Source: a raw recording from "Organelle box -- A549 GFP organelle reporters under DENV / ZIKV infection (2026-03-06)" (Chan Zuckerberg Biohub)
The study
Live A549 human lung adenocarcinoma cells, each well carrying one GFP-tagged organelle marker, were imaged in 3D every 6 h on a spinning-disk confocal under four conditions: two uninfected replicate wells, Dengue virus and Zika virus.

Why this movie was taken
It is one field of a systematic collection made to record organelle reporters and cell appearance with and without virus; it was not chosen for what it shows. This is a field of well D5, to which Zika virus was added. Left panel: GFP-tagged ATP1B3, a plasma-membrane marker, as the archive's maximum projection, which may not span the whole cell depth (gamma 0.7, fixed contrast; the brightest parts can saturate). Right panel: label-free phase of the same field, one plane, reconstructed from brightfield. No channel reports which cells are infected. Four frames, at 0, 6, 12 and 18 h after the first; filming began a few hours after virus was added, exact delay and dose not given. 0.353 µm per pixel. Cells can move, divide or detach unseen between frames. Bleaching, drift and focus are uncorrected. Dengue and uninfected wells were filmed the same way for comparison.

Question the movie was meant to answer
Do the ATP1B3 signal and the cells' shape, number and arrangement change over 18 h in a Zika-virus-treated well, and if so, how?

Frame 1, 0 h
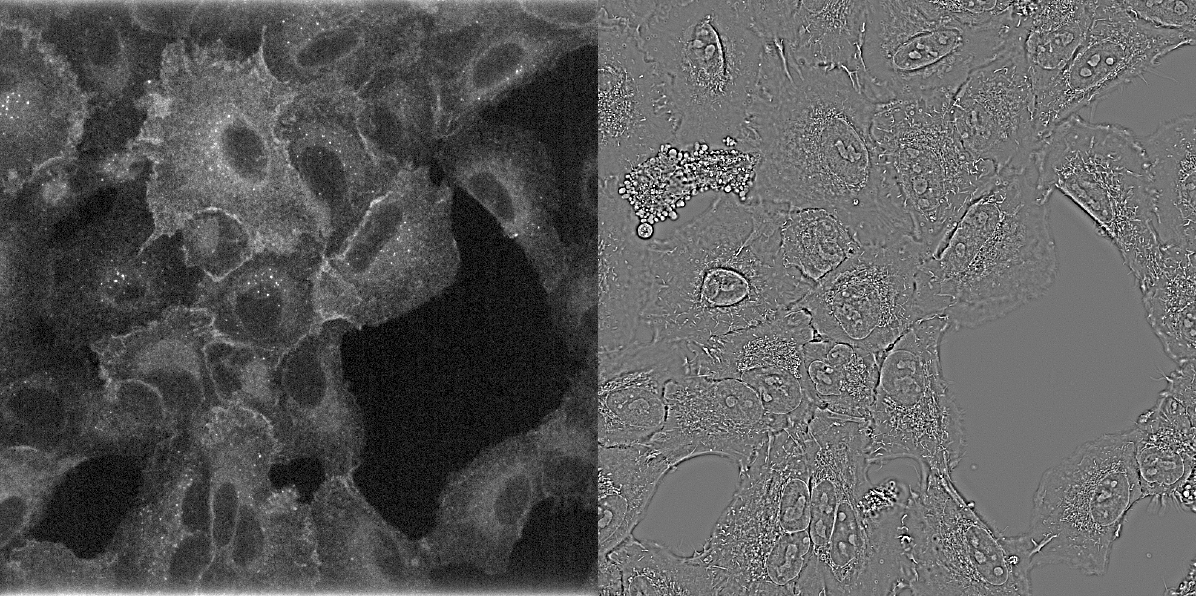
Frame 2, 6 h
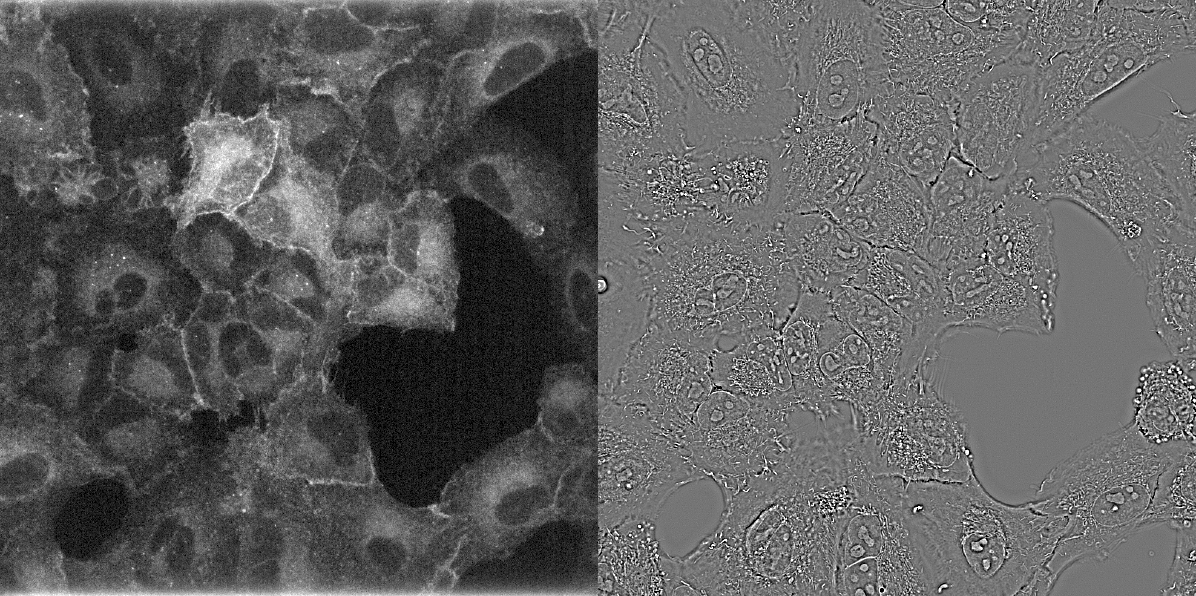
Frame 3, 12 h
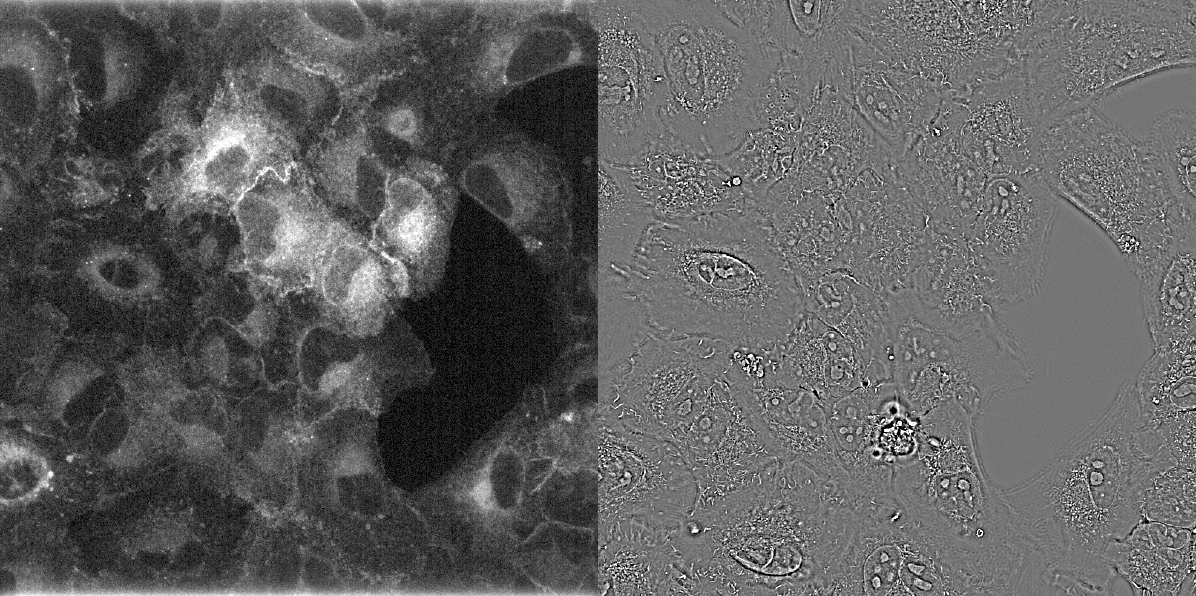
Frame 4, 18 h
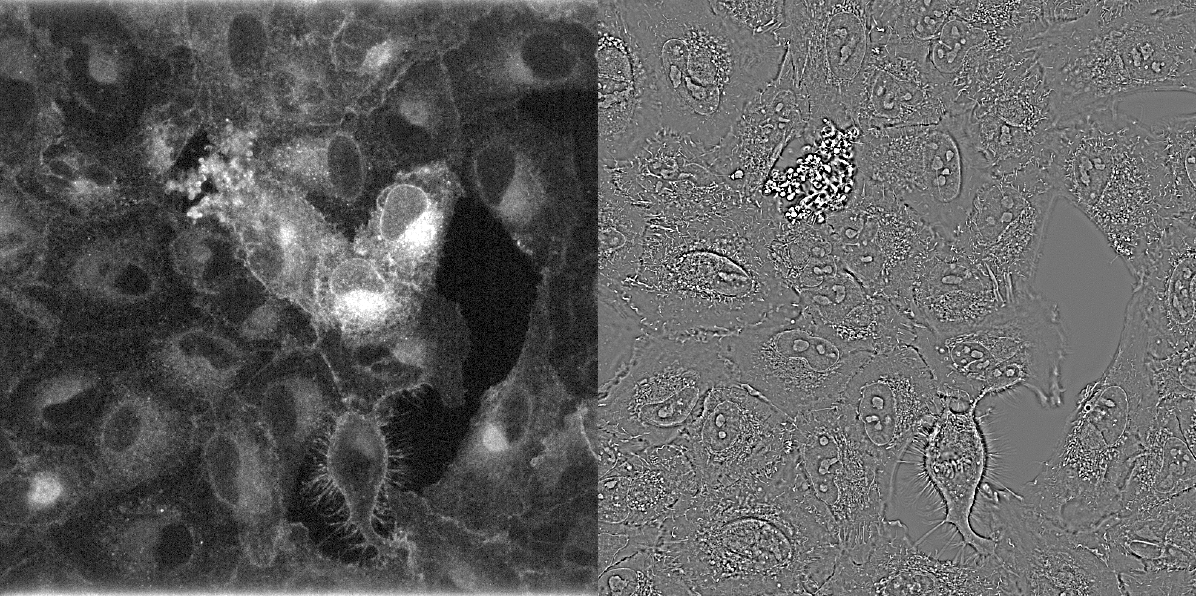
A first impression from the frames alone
Two probable sister cells build up large juxtanuclear ATP1B3 pools and bright nuclear rims in parallel. Frames: from 6 to 18 h both cells change from surface and diffuse signal to a dense pool beside the nucleus, and by 18 h each nucleus has a sharp ATP1B3 rim. Knowledge: β subunits are made in the ER, which is continuous with the nuclear envelope, so rim plus pool suggests subunit held in the early secretory pathway; Zika also gathers ER membranes beside the nucleus. Inference: the matching time course suggests a state inherited from one mother (high reporter dose or infection before division) rather than two independent events. The division was not seen, and no channel reports infection.

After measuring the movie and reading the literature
Pump-protein pools beside nuclei after Zika addition
In a Zika-treated well, two bright neighbouring cells, probably sisters, pile up a normally surface-bound pump subunit beside their nuclei; tighter pools of this sort appear in other virus-treated cells but not in the uninfected cells sampled, while the glowing nuclear rims occur without virus too.

No channel shows infection, ER or Golgi, the division was not filmed, and each virus has one well. Cause and compartment are therefore inferred throughout.

What is seen: ATP1B3, a sodium-pump β subunit, normally sits at the surface. In this Zika-treated field two cells stand at a gap edge where one cell stood at 0 h, with similar combined area. They are probably sisters. Both brighten beside the nucleus from about 0.5 of full scale at 6 h to at least 0.96 at 18 h, where the display saturates. Their total signal doubles at least while the field median is steady. The pool-to-nucleus ratio hardly changes, so a shift out of the surface is not shown.

The nuclear rim is ordinary: eight uninfected nuclei give rim-to-inside ratios of 1.35-1.84, against 1.33-1.56 in these two cells at 18 h, and the ratio does not rise with time. It fits a subunit made in the ER, which is continuous with the nuclear envelope (established knowledge).

To ask whether the pools are special to this pair, I scored the six highest-ranked spots per field at 0 and 18 h, shuffled and with contrast normalised. Strict compact pools: 12 of 24 in virus wells at 18 h, 0 of 12 uninfected, 0 of 36 at 0 h; lenient: 19 of 24 against 1 of 12. I had already seen the fields, so blinding was partial. Ten of the twelve come from three Zika fields, so compact pools do not require one recent mother.

One result speaks against simply placing the pair in this class. The upper cell's pool passed only the lenient score, the lower one was not among the ranked spots, and the automatic detector found only the lower one. Their pools are larger and softer. Excess subunit held in the ER of very bright cells is a real rival, and no uninfected cell is bright enough to test it. Summed cell thickness in the projection could contribute to a juxtanuclear glow; it explains less well the sharp-edged compact discs absent from uninfected fields.

I favour flavivirus-associated condensation of ER membrane, about 50% for this pair and 65% for compact pools in the virus wells sampled. The nearest paper describes perinuclear ER clusters in Zika- and Dengue-infected HeLa cells; live ER signal also rises in Dengue infection, and pump β is held in the ER of A549 cells under high CO2. What remains new is ATP1B3 as the protein involved; no paper found reports it. Co-staining for dsRNA or NS3, calnexin and GM130 in brightness-matched cells, with z-stacks, would decide.

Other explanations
1. Excess β subunit held in ER through high expression, without a virus effect: about 25% for U and L. For: soft large pools, rising total signal, rims also in bright uninfected cells, unassembled subunits stay in ER (PMC8192048). Against: unusual brightness itself rises in the virus well; uninfected maxima stay flat. Untested: no uninfected cell matches them (maximum smoothed 0.50-0.67 versus 0.97).
2. State inherited from one mother: about 15% as necessary cause, n = 1 pair. For: matching levels. Against: compact pools in 10 of 18 ranked candidates across three Zika fields need no shared recent mother. Inherited reporter level may still explain the pair's brightness; infection before division is not excluded.
3. Golgi/recycling compartment or general stress: about 15-20% as pool identity; overlaps with the above.
4. Cell thickness or folded surface membrane added up by the projection: about 10%. Cells keep 801-811 µm² and look flat in phase at 18 h, but the perinuclear zone is thickest; needs the z-stack.
5. Gain, saturation or focus alone: under 3%.
These overlap and do not sum to one.

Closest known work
Nearest: PMC10754076 (opened, passages): Zika concentrates host ER into large perinuclear clusters with NS proteins and dsRNA, in >80% of infected HeLa cells at 32 h; DENV likewise. Same place, similar size; differs in cell line, ER marker and viral staining. Its Figures 1 and 2, by caption, show the comparable picture. Left as new: ATP1B3, a surface-pump subunit, as the protein seen in such pools, in A549, unproven as infection or ER.
PMC9640912 (opened, passages): perinuclear ER signal rises over 20 h in DENV-infected U2OS cells, not in mock.
PMC7073107 (opened, passages): Na,K-ATPase β retained in ER of alveolar epithelial cells including A549 under high CO2; no virus.
PMC8192048 (opened, passages): review; unassembled subunits stay in ER; influenza and SARS-CoV-2 affect pump localisation.
PMC7363852 (opened, passages): pump inhibitors block Zika replication; no pump redistribution in passages read.

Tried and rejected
First peak detector: counted edges, puncta and debris; did not separate conditions well (its counts at 18 h were 38, 46 Zika; 14 Dengue; 34, 21 uninfected). Compact-disc detector (a check returned no output): ratio >2, 0 h to 18 h: Zika main 1-10, ZIKV_1 2-10, ZIKV_5 5-16, Dengue 3-4 (no net rise, 8 at 12 h), uninfected A 1-3, B 6-2; many 0 h and uninfected hits are puncta or membrane. Replaced by shuffled scoring. First rim profile was confounded by plasma membrane. Nuclear rim as an infection sign: rejected, present in uninfected cells. ZIKV_3, DENV_0, uninfected1_4 and uninfected2_4 not opened (limit of five).

